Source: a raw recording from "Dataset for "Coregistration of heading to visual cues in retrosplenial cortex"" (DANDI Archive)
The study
The authors image calcium activity in posterior dysgranular retrosplenial cortex of awake, head-fixed mice inside a round, air-floated chamber with visual cues on its wall, to ask how this cortex relates the sense of heading to visual landmarks. The collection covers local excitatory neurons and incoming axons, with the chamber turned by motor or by the mouse, or the mouse itself turned.

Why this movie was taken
It is one recording of many, not chosen for what it shows. Female mouse SKKS125 (TITL-GCaMP6s, Slc17a7-Cre) has GCaMP6s in excitatory neurons; brightening reports calcium rises from firing. A motor turns chamber wall and floor around her (first rotation block, lit according to the protocol). Heading starts at 219 degrees and falls about 21 degrees/s; full turns end at 17.1, 34.1 and 51.1 s. Cue positions were not recorded. One two-photon fluorescence panel, 1.63 µm per pixel (field about 780 µm). 150 frames, 0.4 s apart, 0 to 59.6 s, each averaging 4 raw frames; an excerpt (raw frames 473-1072 of 7550). Timing assumes 10 frames/s; the file states about 20. Sideways motion corrected, focus shifts remain; slight smoothing, fixed contrast, no bleaching correction. The picture may be rotated or mirrored.

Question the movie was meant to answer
Does the activity of individual neurons vary with heading as the chamber turns, and is any such pattern repeated from turn to turn?

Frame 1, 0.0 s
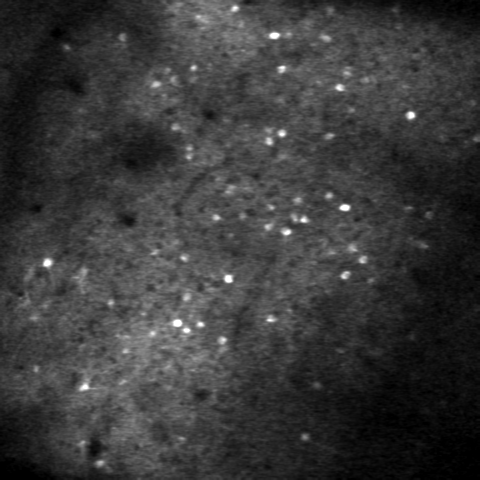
In this patch of posterior dysgranular retrosplenial cortex, excitatory neurons sit in a dense mesh of dendrites and axons, all carrying GCaMP6s. Spikes open voltage-gated calcium channels, and the calcium that enters brightens the sensor, which rises over a few hundred milliseconds and fades over a second or more, so it blurs and lags firing. In other work, this cortex receives visual cortical input and head-direction signals by way of the anterior thalamus, and could anchor heading to landmarks. Here the head is fixed while the chamber turns, so visual cues and floor contact change without vestibular signals of head rotation. A neuron tied to heading or a cue should brighten at the same phase of each 17-s turn.

At the start, at heading 219 degrees, activity looks sparse: a few dozen scattered somata stand out, including a loose cluster near the centre, above a diffuse neuropil glow. Small dark spots in that glow are probably nuclei or quiet somata with little resting fluorescence; larger dark patches and a curved dark strand are probably blood vessels or their shadows. One frame cannot separate neurons firing now from those with high resting calcium or strong expression, and bright neighbours show no evident spatial order by heading.

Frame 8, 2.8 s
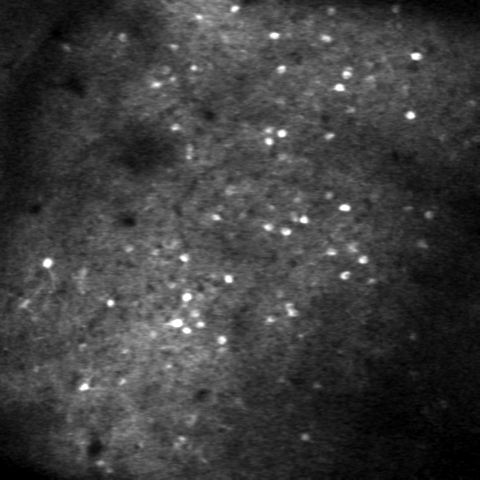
Different excitatory neurons are being recruited one after another as heading falls from 219 to about 160 degrees. A soma near one edge of the field, not visible at first, becomes bright between 0.4 and 0.8 s (heading about 211 to 202 degrees) and stays bright, which suggests a burst followed by continued firing or slow sensor decay. In the lower centre, one neuron climbs more gradually from about 1.6 s, probably as calcium from repeated spikes adds up, and a small group nearby emerges from 0.8 s. Meanwhile a few dim somata in the central cluster fade.

Because close neighbours hold steady, a focus shift is unlikely to explain the strongest rises. Several of the brightest cells barely change, consistent with high expression or sustained calcium, though display saturation could hide modulation.

Staggered onsets would fit neurons preferring different headings or cues, but locomotion, arousal or spontaneous firing could also produce them. The same cells should brighten near these headings around 17 to 20 s if they are tuned.

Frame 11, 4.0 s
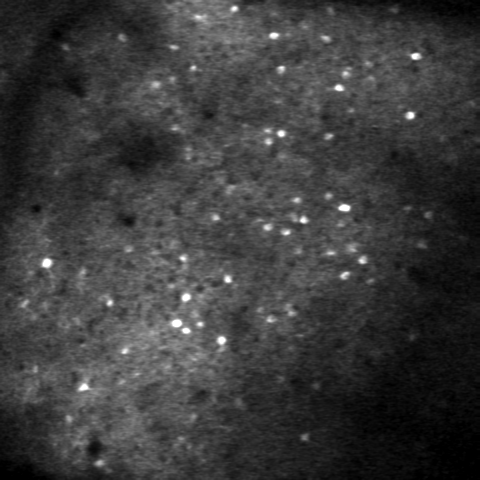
A partly different set of excitatory neurons appears active as heading falls from about 160 to 135 degrees. At the edge of the lower central group, one soma steps up between 3.2 and 3.6 s (heading about 152 to 143) and stays bright, as expected if a burst loads it with calcium faster than it can be cleared. A dim soma farther out climbs gradually from 3.2 s, and another in the central cluster stands out by 4.0 s. Others fade, including a pair below the central cluster, probably as firing slows and calcium is pumped out.

Some of this turnover may be optical: the tapering process on one bright soma disappears, fine dendrites weaken, and small dark spots sharpen nearby, suggesting a slight focus shift. The step in the lower central soma, beside steady bright neighbours, is the firmer candidate for firing. If heading or a cue drives it, it should recur near 20 s.

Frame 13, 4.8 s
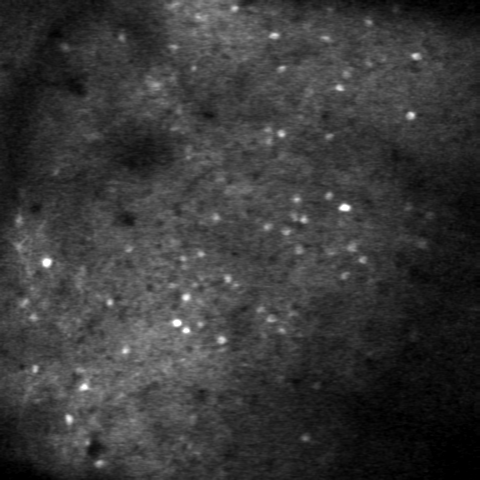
The imaged plane has probably moved slightly relative to the neurons, so most brightness changes here, as heading falls from about 135 to 117 degrees, are weak evidence of firing. Somata throughout the field, including steadily bright ones far apart, dim progressively from 4.0 to 4.8 s. Meanwhile fine processes emerge near one edge and a different set of dim somata appears. Many unrelated neurons clearing calcium together could also dim, but would not bring in new fine structure. The mouse shifting posture or running could push the brain up or down; her behaviour is not visible here. Two very bright cells barely change, perhaps because display saturation hides a loss.

One soma near the bottom edge of the tissue brightens sharply between 4.4 and 4.8 s while its bright neighbour dims. It may have fired, but could equally have come into focus. The fading and turnover noted at 4.0 s now also look more likely to be partly optical.

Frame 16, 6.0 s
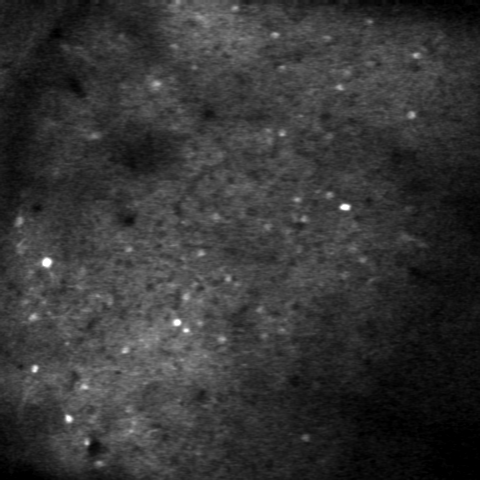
The neurons probably keep moving relative to the imaging plane, so the widespread fading as heading falls from about 117 to 92 degrees is poor evidence that they stop firing. Somata in the central cluster, lower centre and far side of the field dim together over 1.2 s. That pace also fits calcium clearance and GCaMP6s decay, but meanwhile many small dark profiles, probably nuclei or weakly labelled cells, sharpen between them and new fine processes appear. The neuropil glow between somata holds up better, which argues against a general loss of light.

A few neurons go the other way. A soma near the lower edge of the tissue brightens through 5.6 s and stays bright, but it takes on a two-lobed outline, so a new optical section through it, or through two touching cells, is as likely as firing. Another beside a dark vessel-like gap also strengthens. If the plane returns, the faded cells should reappear together, regardless of their heading preference.

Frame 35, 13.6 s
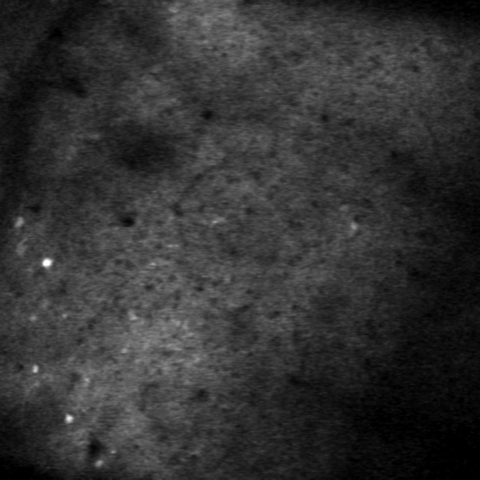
The plane now probably cuts a different depth through most of this cortex, so the near-silence as heading falls from about 92 through 0 to 292 degrees says little about tuning. Scattered somata fade further by 9.6 s, while the neuropil glow persists and small dark profiles, probably quiet somata or nuclei, remain crisp between them. The very bright neuron far from the edge shrinks and dims over several seconds, and the bright lower-central pair is lost by about 9.6 s, so their earlier steadiness partly reflected saturation. Several bright somata along one edge persist, perhaps because the tissue tilted or these cells span more depth.

The best firing candidate is a lower-central profile, a small soma or dendrite, that brightens between 9.6 and 11.2 s (heading about 16 to 343 degrees) and largely fades by 13.6 s. That course fits a GCaMP6s transient, with nearby dark profiles little changed, but brief refocusing remains possible. Heading or cue tuning predicts a return around 27 to 28 s, if the plane still includes it.

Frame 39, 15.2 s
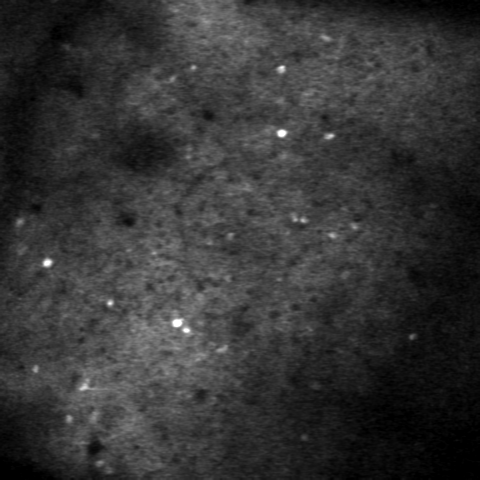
The cortex is probably moving back toward its earlier depth, carrying previously bright neurons into the imaging plane as heading falls from about 292 to 258 degrees. A bright neuron beyond the central cluster and the lower-central pair reappear at their old positions, faintly by 14.0 s and strongly by 14.4 s. After little change to 14.8 s, they strengthen again by 15.2 s, along with somata in the central cluster and farther out. This is the joint return expected from refocusing. Meanwhile two somata near the lower edge of the tissue dim, as if leaving the plane, though another edge neuron stays bright.

The return is not a full reversal. The very bright neuron far from the edge that faded last on the way out stays dark, so either it has fallen silent or the plane now cuts a somewhat different depth from the opening seconds. A burst of shared firing, perhaps with running or arousal, could also raise calcium this fast, but it explains the opposite changes at the edge less simply. These returns are therefore weak evidence for heading tuning, and comparisons with 0 s near 219 degrees will need caution. Many central somata remain faint.

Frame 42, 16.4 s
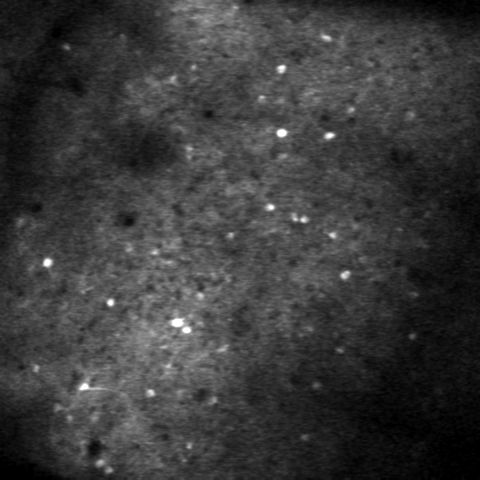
Neurons throughout this cortex keep returning to view as heading falls from about 258 to 233 degrees, most simply because the tissue is settling at a depth nearer to, but not the same as, that of the opening seconds. Dim somata in widely separated places emerge gradually, dark profiles between them soften, and the soma near the lower edge regains a long thin process, probably a dendrite, which calcium entry alone would not readily explain. A soma beyond the central cluster strengthens steadily from 15.6 s and by 16.0 s shows a bright rim around a darker centre, as expected when the plane crosses cytoplasm holding GCaMP6s around a nucleus that largely excludes it.

One central neuron behaves differently. It is weak at 16.0 s (heading about 241 degrees) and bright at 16.4 s, while the adjacent pair hardly changes and the pattern of dark profiles is already nearly steady. A burst of spikes is therefore likelier here, though refocusing is not excluded. If heading or a cue drives it, it should brighten again near 33 s.

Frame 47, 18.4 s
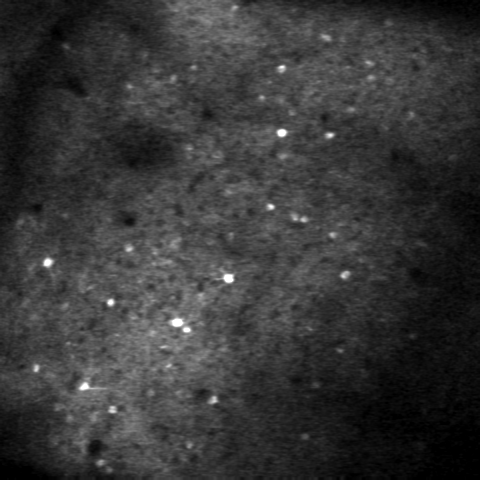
One excitatory neuron between the central cluster and the lower-central pair has probably fired a strong burst. It is indistinct at 17.6 s (heading about 208 degrees), clear at 18.0 s, and among the brightest cells at 18.4 s (about 191 degrees), when short processes radiate from its soma. Spikes invading the proximal dendrites would load both with calcium. The lower-central pair, the cell with the long thin process and the dark profiles hold nearly steady, so refocusing is a poor explanation. A soma in the same place was already bright at 0 s, at heading 219, and stayed so to 4 s. On this turn it is dim at 219 and fires only later, so sharp tuning to one heading does not fit well, although the plane differs between turns. A heading or cue response should recur near 35 s.

A soma beside a dark vessel-like gap and a small one near the lower edge also strengthen, while another between them fades gradually; these are probably firing changes, given the steady surroundings.

The chamber has now completed a turn. No edge soma clearly repeats the abrupt 0.4–0.8 s onset around 17.5–17.9 s, which weakens tuning for that cell, although the plane may differ. The central neuron that rose at 16.4 s remains visible, suggesting continued firing or better focus rather than one brief burst.

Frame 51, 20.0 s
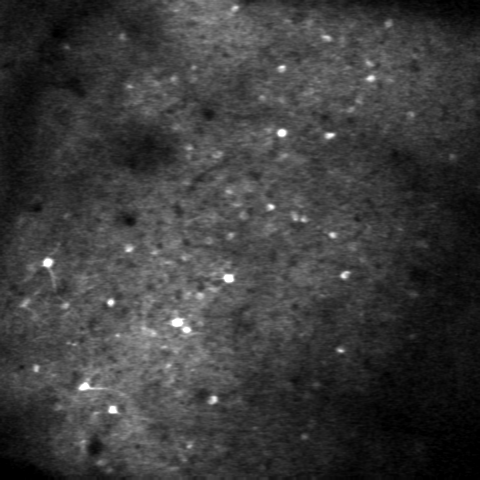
Two separate excitatory neurons have probably fired bursts as heading falls from about 191 to 157 degrees. A soma near the lower edge of the tissue brightens between 18.8 and 19.2 s (heading about 182 to 174) and stays bright, and one far across the field jumps between 19.6 and 20.0 s (about 165 to 157) while an adjacent soma barely changes. If heading or a cue drives them, they should brighten again near 36 and 37 s.

A bright cell at one side gains branching processes by 19.2 s as dim profiles appear around it. Spikes could load its dendrites with calcium, but the new neighbours favour a slight local depth shift, as do faint somata emerging elsewhere.

The neuron that burst by 18.4 s stays bright while its processes weaken; thin dendrites generally clear calcium faster than somata, though focus could contribute. The lower-central step seen at 3.2–3.6 s is not due again until about 20.3–20.7 s, so that test remains open.

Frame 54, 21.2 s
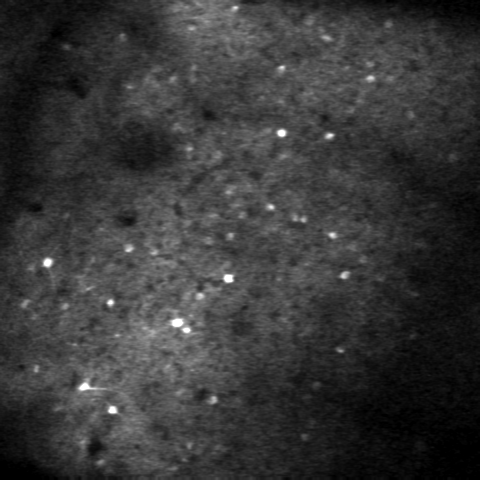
Many neurons dim slightly and together as heading falls from about 157 to 132 degrees, most by 20.8 s, but the cortex shows no clear change of depth. Somata far across the field, in the central cluster and near the lower edge lose on average about a tenth of their brightness from 20.0 to 21.2 s. The neuropil glow dips with them, while the pattern of dark profiles hardly changes. That suits a very small displacement or a mild shared fall in activity, not the large shift of the first turn. A short new process beside a bright side neuron could reflect either a slight local tilt or calcium in a dendrite. The brightest cells hold, perhaps through saturation.

No lower-central soma repeats the abrupt step expected at 20.3–20.7 s. The position of the neuron that stepped up between 3.2 and 3.6 s is nearly dark, although the pair beside it is bright and in view. This weakens heading or cue tuning for that neuron, unless the present depth misses it.

The first turn's widespread loss began near these headings. Its absence here argues against brain movement tied to a fixed phase of the rotation, though two turns cannot settle that.

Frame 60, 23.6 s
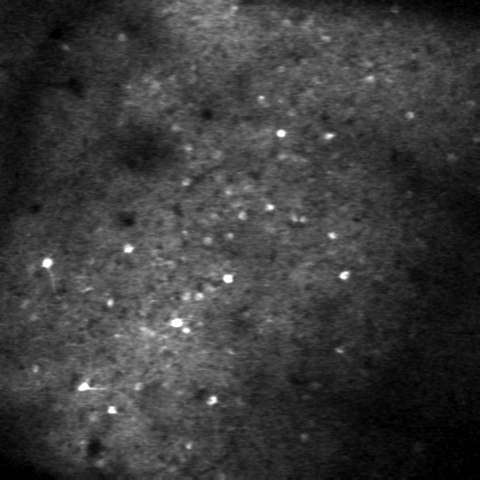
Two excitatory neurons become candidates for firing as heading falls from about 132 to 81 degrees. A soma appears beside a dim cell between the central cluster and the lower-central pair from 21.2 to 21.6 s (heading about 132 to 123) and stays visible while that neighbour changes little. It sits where a lower-central neuron climbed from about 1.6 s, near heading 185, so if it is that cell it has not repeated its heading. A soma beside a dark vessel-like gap strengthens from 21.6 to 22.4 s (about 123 to 106), then holds, as expected if repeated spikes outpace calcium clearance. It is not the cell that strengthened between 4.8 and 6.0 s, which lay beside a different gap nearer the tissue edge, and it was dark at that phase of the first turn. The plane differed then, so this is not a fair failure.

The lower-edge neuron's thin process lengthens and shortens repeatedly, and some distant somata fade while other small ones emerge. Yet the dark profiles stay in place, and the central cluster and lower-central pair remain visible, so this turn has not repeated the first turn's widespread loss. That weakens the suspicion of movement locked to heading.

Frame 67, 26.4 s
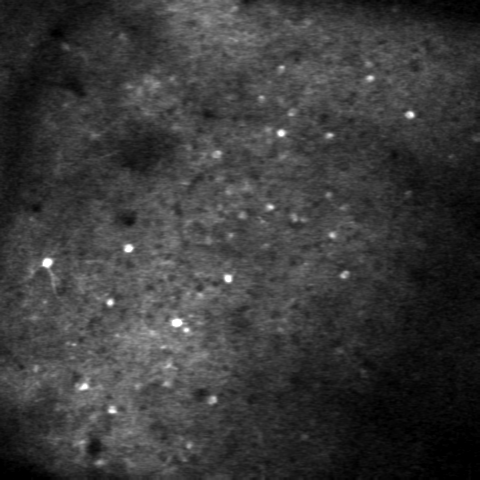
Several neurons lose brightness as heading falls from about 81 to 22 degrees, and it is unclear whether they are falling silent or starting to leave the imaging plane. A small group above the lower-central pair and several central somata fade, mostly between 24.4 and 25.6 s. The pattern of dark profiles hardly changes over that time, so waning firing with calcium clearance is at least as likely as a slip. By 26.0–26.4 s the bright side neuron shows branching dendrites while the lower-edge neuron's process shortens and disappears, which suggests a slight movement beginning near that edge. The loss is milder and later in the turn than before, which argues against movement strictly locked to heading.

Two neurons brighten. A small soma between the side neuron and the lower-central pair strengthens between 24.4 and 24.8 s (heading about 64 to 56) and stays bright, but it was as bright from 16 to 20 s, so this is a recovery and not a response confined to one heading. One far across the field climbs gradually, and most clearly from 25.6 s (about 39), as if repeated spikes add calcium. It sits where a soma was bright from 0 to 4 s, at headings of about 219 to 135 degrees, and it was dim at those headings this turn. That speaks against simple heading tuning, with the caution that the depth differed.

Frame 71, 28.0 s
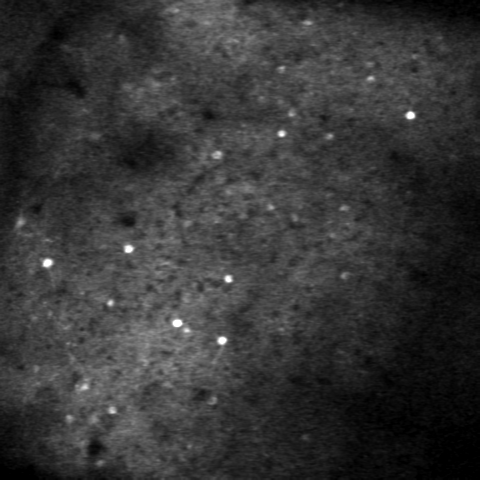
One neuron next to the lower-central pair has probably fired a strong burst: its soma is barely visible at 26.8 s (heading about 13 degrees), among the brightest at 27.2 s (about 5 degrees), and still bright at 28.0 s. A thin process, probably a dendrite, appears with it. It is not the lower-central profile that brightened between 9.6 and 11.2 s, which lies about 150 µm away and does not return now, although the present plane may not include it. The bursting soma instead sits where a neuron was bright from 0 to 5 s and stepped up near 3.6 s, at heading about 143 degrees. It was dark at that heading on this turn, so its activity does not follow heading alone.

Depth drift is a real companion here but a poor cause of this step. From 26.8 s the dark profiles begin to change, somata dim by about a quarter on average, the side neuron loses its dendrites, and a new soma with fine processes emerges near the tissue edge by 27.6 s. All this is gradual, whereas the burst takes one frame. The neuron far across the field that climbed from 25.6 s stays bright as others dim, which favours continued firing.

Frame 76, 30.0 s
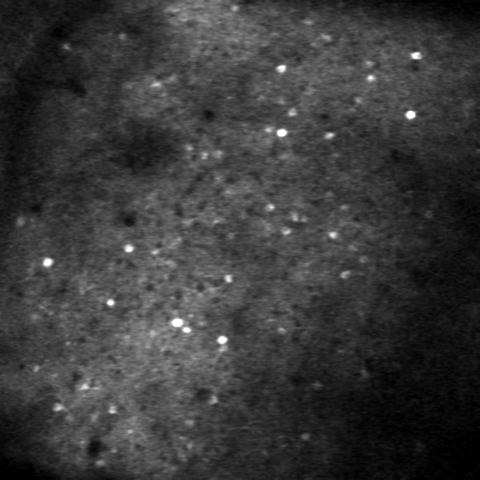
Neurons across this cortex are coming back into view as heading falls from about 349 to 306 degrees, probably because the tissue is sliding back toward its earlier depth. Several central and distant somata rise together, with a clear joint step between 28.4 and 28.8 s and more by 30.0 s, while the edge neuron with fine processes that had appeared by 27.6 s dims. Shared firing, perhaps from arousal, would not so simply explain those opposite changes. A soma on the far side of the central cluster belongs to this joint step and regains only its former brightness. The first turn's joint return came later, near 284 degrees, so any link between movement and rotation remains loose.

One soma far across the field is a better firing candidate. It had been dark since the plane returned at 14–16 s, appears at 28.8 s (heading about 332 degrees) and is among the brightest cells by 30.0 s. It occupies the place of the edge soma that switched on between 0.4 and 0.8 s, near heading 205. If it is that neuron, its onset has moved by more than 100 degrees between turns, which argues against simple heading tuning, although the first onset was seen at a different depth.

The neuron that burst at 27.2 s stays bright while its thin process weakens, fitting faster dendritic calcium clearance, though focus or saturation could contribute.

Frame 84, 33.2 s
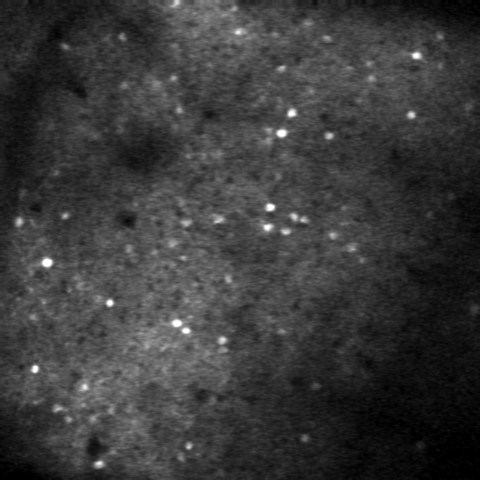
A small group of excitatory neurons becomes active nearly together as heading falls from about 306 to 238 degrees. Between 30.4 and 31.6 s (heading about 297 to 272) at least three central-cluster somata brighten, including the one that rose at 16.4 s, along with one above the lower-central pair and a smaller one nearer the side. The lower-central pair and most dark profiles hold steady, so shared firing is likely. Four of these sit where somata were bright in the first 4 s, at quite different headings, so the group may instead be partly refocusing toward that opening depth. The neuron that rose at 16.4 s brightens near 297–285 degrees this time, earlier in the turn than the 33-s return predicted.

The neuron that burst at 18.4 s fades steadily from about 29 to 32.4 s. That slow fall, at nearly constant depth, fits waning firing and calcium clearance.

From 32.4 s the tissue moves abruptly: by 33.2 s the dark profiles match neither earlier view, many somata dim together and others appear. The rapid fade of the soma above the lower-central pair between 32.4 and 33.2 s, the dimming of the neuron that burst at 27.2 s, and the jump of one toward the lower side edge all fall in this interval, so none is good evidence about firing. The first turn showed no such movement at this heading.

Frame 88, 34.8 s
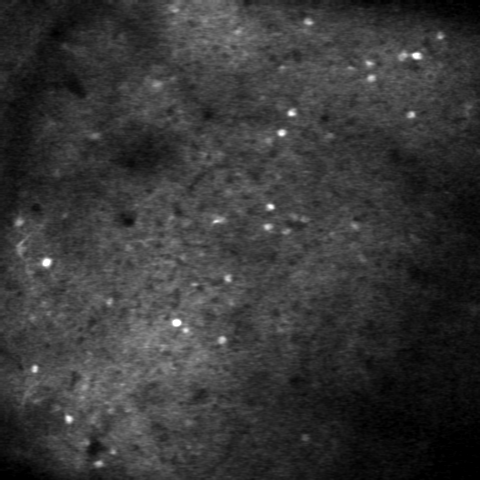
The tissue has probably slipped to a new depth as heading falls from about 238 to 204 degrees, so the widespread fading says little about tuning. Two neighbours in the central cluster, a distant soma and one of the lower-central pair dim, mostly between 33.6 and 34.4 s. Over the same period the dark profiles come to resemble those seen around 8–13 s, a thin dark strand, probably a small vessel, sharpens above the central cluster, and branching dendrites appear near the side edge. Beside the central cluster a short bright streak, probably an obliquely cut dendrite or the edge of a cell, appears and persists. Calcium clearance could dim somata this fast, but would not restore an earlier pattern of unlabelled structure. The previous two passes through 219 degrees brought no such loss, which further weakens the idea of movement locked to heading.

One soma near the lower edge jumps between 34.0 and 34.4 s (about 221 to 212 degrees) and stays bright. The same soma appeared during the first depth shift and faded on the return, so refocusing is the likelier cause. The neuron that burst at 18.4 s partly recovers by 34.0 s, as the brief excursion at 33.2 s ends, then weakens; its predicted return near 35 s has not shown as a fresh burst.

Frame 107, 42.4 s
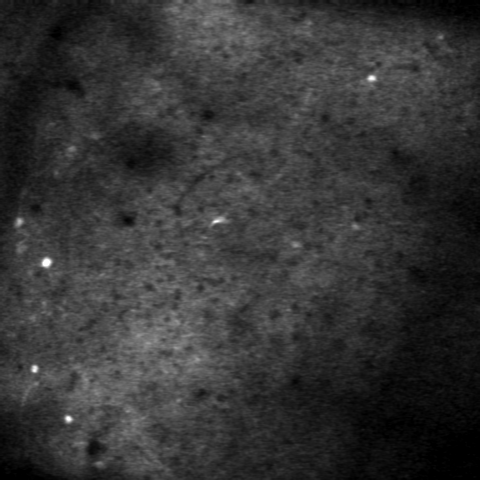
The tissue has probably settled at the depth reached on the first turn, so the near-silence as heading falls from about 204 to 44 degrees is poor evidence of neurons falling silent. Central and distant somata fade sharply by 36.0 s and are mostly gone by 38.4 s; the bright lower-central neuron follows more slowly, as saturation would predict. Meanwhile the probable vessel lengthens into a clear arc and dark profiles sharpen, which calcium clearance would not cause. The bright streak beside the central cluster and several side-edge neurons persist, again suggesting tilt or greater depth span. The predicted returns near 35 and 36 s therefore get no fair test. The first turn's loss began later in the turn, again arguing against movement locked to heading.

One far-field neuron outlasts its neighbours. It is the one that jumped at 20.0 s, not the one that climbed from 25.6 s, whose position stays dark. It rises modestly from 36.4 s, peaks near 38.8 s, dims by 41.2 s, then brightens strongly by 42.4 s (about 69 to 44 degrees). With the dark profiles steady, these swings are probably firing. They follow no single heading: the first jump came near 157–165 degrees, and only a weak rise marks the return due near 37 s.

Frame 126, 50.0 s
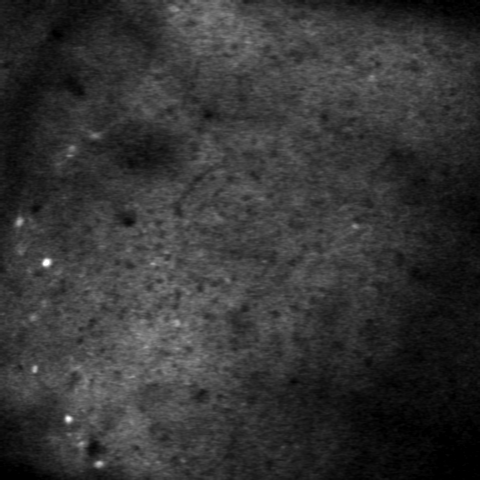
Most of the imaged neurons remain out of view as heading falls from about 44 through 0 to 243 degrees, because the cortex has stayed at its shifted depth: the arched vessel and the crisp dark profiles persist. Tests for cells seen only at the other depth fail without ruling out tuning. One test is fairer. The lower-central profile that brightened between 9.6 and 11.2 s was seen at nearly this same depth, yet it stays dark at the matching headings near 44–46 s. That transient was therefore probably not driven by heading alone. By this phase of the first turn the cortex had begun to return, so its movement is not tightly locked to heading.

The far-field neuron that brightened by 42.4 s rebounds between 45.2 and 46.0 s, then fades and is nearly gone by 50.0 s. At a steady depth, renewed then waning firing with calcium clearance explains this, although the bright central streak fades in parallel and slow drift could contribute.

A side-edge soma rises between 44.8 and 46.0 s (heading about 353 to 327) and then decays gradually, like a GCaMP6s transient. No clear rise marked the same headings on the first turn, at a similar depth. Fine processes appear beside it, so refocusing could contribute. Another edge neuron dims after 46.4 s, while one beside the dark vessel-like gap near the lower edge strengthens.

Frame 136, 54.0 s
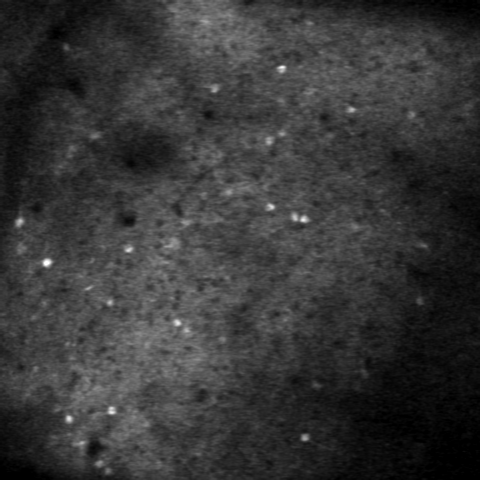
The cortex is probably moving only partway back toward its earlier depth as heading falls from about 243 to 158 degrees, bringing some neurons back into the imaging plane. One of the paired central somata emerges by 51.2 s and both are clear by 52.0 s, along with widely separated cells. They weaken slightly to 53.2 s, then strengthen together by 54.0 s. Two edge somata fade meanwhile, but the dark profiles still mostly resemble the shifted depth, and many somata remain faint. Both slight refocusing and shared firing may contribute. This return comes later in the turn than the previous two, again arguing against movement locked to heading.

Two neurons offer the closest approach yet to a repeat. One below the small dark vessel-like spot jumps between 51.2 and 52.0 s (about 217 to 200 degrees); it also rose from 16.4 s, near 233–210 degrees, but then it stayed bright for most of the turn, whereas now it dims by 54.0 s. The small soma near the lower edge that brightened by 19.2 s, near 174 degrees, rises again from 53.2 to 53.6 s (about 175 to 166). Both onsets coincide closely with neurons returning to view, and neither was seen on the third turn at the shifted depth, so tuning remains unproved. No repeat of the 18.4-s burst appears near 52 s, though incomplete refocusing makes that test weak.

